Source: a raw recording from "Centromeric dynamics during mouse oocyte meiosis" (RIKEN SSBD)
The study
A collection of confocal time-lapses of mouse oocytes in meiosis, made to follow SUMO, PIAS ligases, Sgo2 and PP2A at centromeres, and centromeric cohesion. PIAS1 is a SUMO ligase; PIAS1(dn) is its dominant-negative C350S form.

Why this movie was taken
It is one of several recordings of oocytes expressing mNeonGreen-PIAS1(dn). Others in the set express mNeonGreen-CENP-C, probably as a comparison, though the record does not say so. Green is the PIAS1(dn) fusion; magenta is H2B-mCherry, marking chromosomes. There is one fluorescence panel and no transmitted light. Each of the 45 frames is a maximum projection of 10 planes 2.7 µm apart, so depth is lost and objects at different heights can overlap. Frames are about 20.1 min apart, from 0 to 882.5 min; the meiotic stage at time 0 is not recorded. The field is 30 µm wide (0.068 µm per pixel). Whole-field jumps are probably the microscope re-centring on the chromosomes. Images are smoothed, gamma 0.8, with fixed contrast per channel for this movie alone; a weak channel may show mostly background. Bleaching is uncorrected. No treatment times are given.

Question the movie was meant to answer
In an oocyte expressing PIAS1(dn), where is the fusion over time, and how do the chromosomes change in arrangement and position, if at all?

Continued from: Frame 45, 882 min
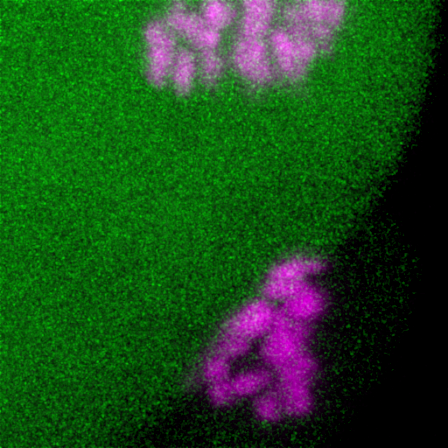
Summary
At 0-20 min, the prophase I nucleus holds PIAS1(dn) inside its envelope. By 40 min the envelope has broken down, the fusion has diluted into the cytoplasm and the bivalents have condensed. They spread to over 25 µm by 80-120 min, probably pushed by microtubules. Several then elongate along shared directions, as expected when homologous kinetochores are pulled apart while chiasmata hold. The set shrinks to about 17 µm by 441 min while turning back and forth, without an edge-on plate coming into view.

Between 441 and 461 min it gives way to two sets about 17 µm apart, probably anaphase I as separase opens arm cohesion. The set nearer the cortex carries about half of the earlier H2B-mCherry signal. The oocyte's retained chromosomes clump by 501 min, open into a band by 542 min, then scatter and regroup. By 882 min they form an ordered, metaphase II-like row, cut off by the field edge. The probable polar-body set barely rearranges, consistent with little spindle activity.

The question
The movie answers this partly. Bulk localisation is clear: PIAS1(dn) is nuclear at 0 and 20 min, and diffuse in the cytoplasm from 40 min onward, slightly depleted around the prometaphase chromosomes, probably where the spindle lies. It forms no visible foci on chromosomes (120, 281, 441, 882 min). CENP-C in another oocyte of this data set forms about 40-110 detectable chromosome-associated foci per frame, so strong centromeric enrichment would have been seen, but a small pool could be missed.

Chromosome changes are also visible: condensation (40 min), dispersal (60-120 min), gathering (241-441 min), probable homolog separation (461 min) and regrouping (501-882 min). Plate quality, equal segregation of individual chromosomes and sister cohesion remain unresolved because depth is lost and sets leave the field. A CENP-C oocyte recorded in parallel was also loosely arranged at 321 min, had divided by 381 min, and later showed about 20 scattered bodies over 15 by 12 µm, much as here. Loose-looking sets therefore cannot be assigned to PIAS1(dn) from this movie.

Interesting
1. Cytoplasmic PIAS1(dn) signal rises from 60 through 441 to 882 min despite possible bleaching, as it does in three other oocytes expressing it, while the polar body's signal falls. A dip at 221 min and jump at 241 min occur in the parallel oocytes too, so those are imaging effects. Continued synthesis in the oocyte could explain the overall trend. Confidence: high for the rise, low to moderate for its cause. Test: blot the fusion over time, block translation, and measure single planes.

2. Homologs probably separated from a set that looked loose at 441 min. A plate seen obliquely or nearly face-on is a good explanation: bivalents looked short, and the near set at 461 min was as long as it was wide. Another PIAS1(dn) oocyte did show an edge-on plate before dividing. Anaphase without full alignment is not excluded. Confidence: moderate for a tilted view. Test: image in 3D every few minutes with kinetochores, Mad2 and securin labelled, alongside wild-type PIAS1 and uninjected controls.

3. Most bivalents turned together by up to 20-30° at a time between 301 and 441 min, reversing at 321-341 and 381-401 min, and by more than the oocyte edge did. This suggests a rocking spindle. Confidence: moderate to high for the turning, low for mechanism. Test: label microtubules and poles, then disrupt actin or microtubules separately.

